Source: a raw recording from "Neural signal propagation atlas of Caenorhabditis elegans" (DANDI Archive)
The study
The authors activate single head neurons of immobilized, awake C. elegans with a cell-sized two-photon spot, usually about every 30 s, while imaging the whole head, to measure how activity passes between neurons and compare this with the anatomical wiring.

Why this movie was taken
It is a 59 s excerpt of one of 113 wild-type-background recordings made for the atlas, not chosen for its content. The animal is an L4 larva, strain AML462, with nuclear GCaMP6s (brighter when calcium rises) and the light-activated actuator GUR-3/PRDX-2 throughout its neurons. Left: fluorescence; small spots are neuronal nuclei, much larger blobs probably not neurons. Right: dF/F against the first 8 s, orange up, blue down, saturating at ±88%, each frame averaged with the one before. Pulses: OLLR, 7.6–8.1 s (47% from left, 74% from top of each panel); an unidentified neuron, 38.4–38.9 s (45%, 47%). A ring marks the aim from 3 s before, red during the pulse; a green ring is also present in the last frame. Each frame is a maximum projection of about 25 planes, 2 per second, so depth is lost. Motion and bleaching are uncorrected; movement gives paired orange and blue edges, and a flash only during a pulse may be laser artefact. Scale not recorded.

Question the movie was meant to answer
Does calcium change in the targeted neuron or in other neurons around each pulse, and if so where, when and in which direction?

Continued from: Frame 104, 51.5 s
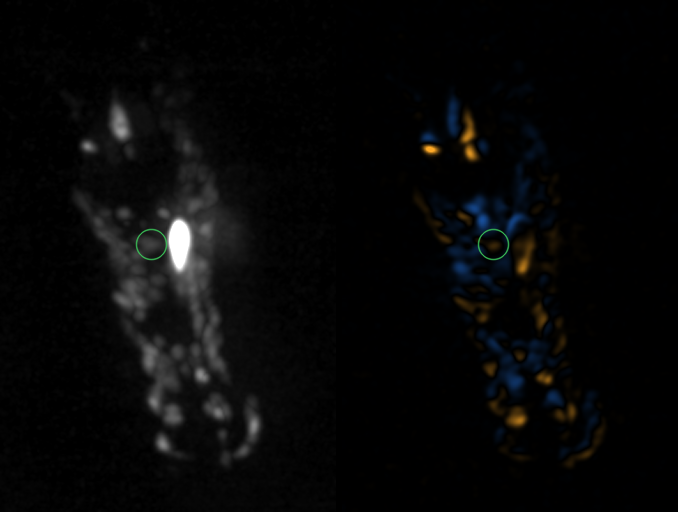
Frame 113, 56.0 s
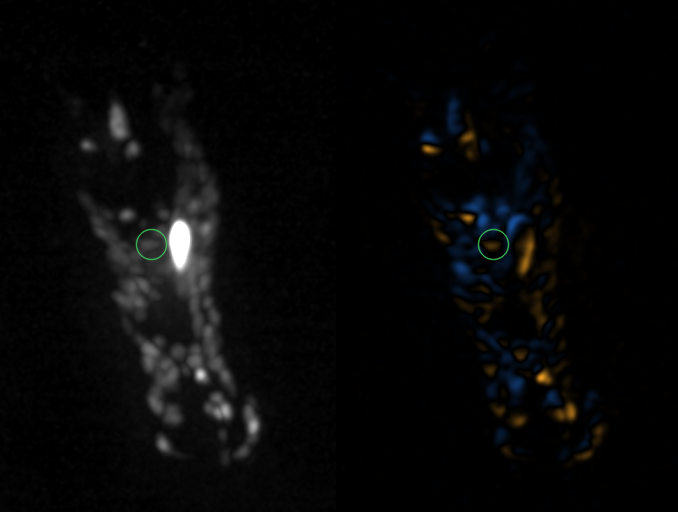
The second target neuron brightens further, about 14 to 16 s after its pulse. Its nucleus strengthens from 53.0 s to about twice its pre-pulse level at 54.5–55.0 s, as a compact patch without a matching decrease, while the excess along the bright body does not grow with it. A real calcium rise in the aimed neuron is now the likeliest reading, whether driven slowly by the pulse or spontaneous. The patch shrinks partly by 56.0 s as the head shifts and the isolated group's paired edges weaken.

The early responder across from OLLR stays raised on average, but its nucleus swings about twofold between successive volumes from 52.0 to 53.5 s. Calcium cannot clear and refill that fast, so alternating depth sampling on top of a maintained elevation, about 48 s after OLLR's pulse, fits better. The large nucleus beyond OLLR dims and the cluster beyond the early responder brightens by 56.0 s, so motion probably explains these opposite changes.

The neuron beside the bright body that had regained brightness fades again between about 52 and 55 s. The target keeps rising as this neighbour falls, so one shared depth shift does not explain both. Evoked inhibition is possible for the neighbour but not separable from depth.

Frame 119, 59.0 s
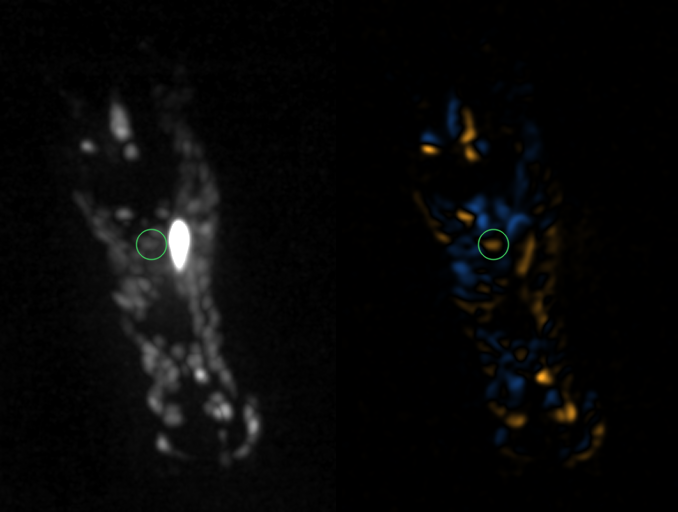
The second target neuron reaches its highest calcium signal about 18.5 to 19 s after the pulse, so the loss at 56.0 s was not lasting clearance. The patch strengthens from 56.5 s, is clearest around 57.5–58.0 s, when the nucleus is more than twice its pre-pulse level, and eases by 59.0 s. As it peaks, the large nucleus beyond OLLR also strengthens, while the excess along the bright body and that in the cluster beyond the early responder weaken; all partly reverse by 59.0 s. Small head movement probably adds these fluctuations to a rise that has built up since about 2 s after the pulse. That course fits a slow evoked response, but a single trial cannot exclude spontaneous activity.

The early responder stays high through these shifts, about 51 s after OLLR's pulse, which supports maintained depolarization or continuing input, although its cause is unproven. Beside the bright body, the decrease that had lifted has returned, and its neighbour never recovered. Because both dimmed before the second pulse, and depth changes accompany their course, evoked inhibition remains unsupported.

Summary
Head neurons pass graded signals through synapses, gap junctions and peptides, and nuclear GCaMP6s reports the resulting calcium with a delay. Before OLLR's pulse, most apparent activity was deformation of the head, but the inner nucleus in the aimed area was already dimming. During the pulse (7.6–8.1 s) the target barely changed. One neuron across the midline space then brightened over about 3 s. From about 12 s the large nucleus beyond OLLR rose and stayed up, and two nuclei at the rim of the aimed area rose from 12.5–14 s, joined from about 14 s by a neighbour of the early responder. The target nuclei faded by 34–35 s and the neighbour by about 42 s, while the early responder stayed raised to 59 s, suggesting maintained depolarization or continuing input. The second target flashed at 38.0–38.5 s and was back at baseline by 39.5 s, then brightened slowly from 40.5 s to more than twice its pre-pulse level at 57.5–58.0 s. Brief head jerks at 28.0 and 43.0 s, probably muscular, altered many signals, and alternate volumes sampled depth differently.

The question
This movie answers the question partly. After OLLR's pulse, the clearest change is an increase in the early responder across the midline space (8.0–11.5 s, still present at 59.0 s). Two nuclei at the rim of the aimed area also rise, but only from 12.5–14 s, and it is unclear whether either is OLLR. The second target's flash at 38.0–38.5 s looks like movement with some laser light, but its later slow increase (40.5–59.0 s), while most nuclei around it stay steady, is a good candidate for an evoked response. Nuclei near the bright body dim from about 4–8 s, and one brightens again at about 43–52 s; depth change is as likely as inhibition. With one pulse per target and uncorrected motion, the movie shows timing but not causation.

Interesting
1. The early responder stays raised for about 50 s, long after the target area has quieted. It may hold a plateau potential, as reported in RMD and ASE neurons [PMC7704255], or receive steady input. I am fairly sure of the elevation and unsure of its cause. Identifying the cell, recording its voltage and repeating pulses and sham trials at random times would test this.

2. The second target's nucleus begins to rise about 2 s after its pulse and builds for some 17 s. Some aimed neurons in other animals of this dataset also rise over several seconds, while others do not respond. It may be slow evoked calcium entry or a spontaneous rise. I am fairly sure of the rise, with moderate confidence in the link to the pulse. Repeated pulses, sham trials and worms without the actuator would test it.

3. The early responder's neighbour and one target-area nucleus rise nearly in step around 14–15 s and decline roughly in parallel from about 20 s. They may be a coupled pair or share input. Confidence is low. Motion-corrected traces over many trials, gap-junction mutants and silencing one cell would test it.

4. Beside OLLR's target, on its inner flank, a nucleus that is bright in the first 4 s loses about a third of its signal by 11 s and never recovers. The decline starts before the pulse and stays on the nucleus, so a spontaneously active neuron may have fallen quiet; slow depth drift is the alternative. Tracking nuclei in the original volumes against a calcium-insensitive nuclear marker would separate these.

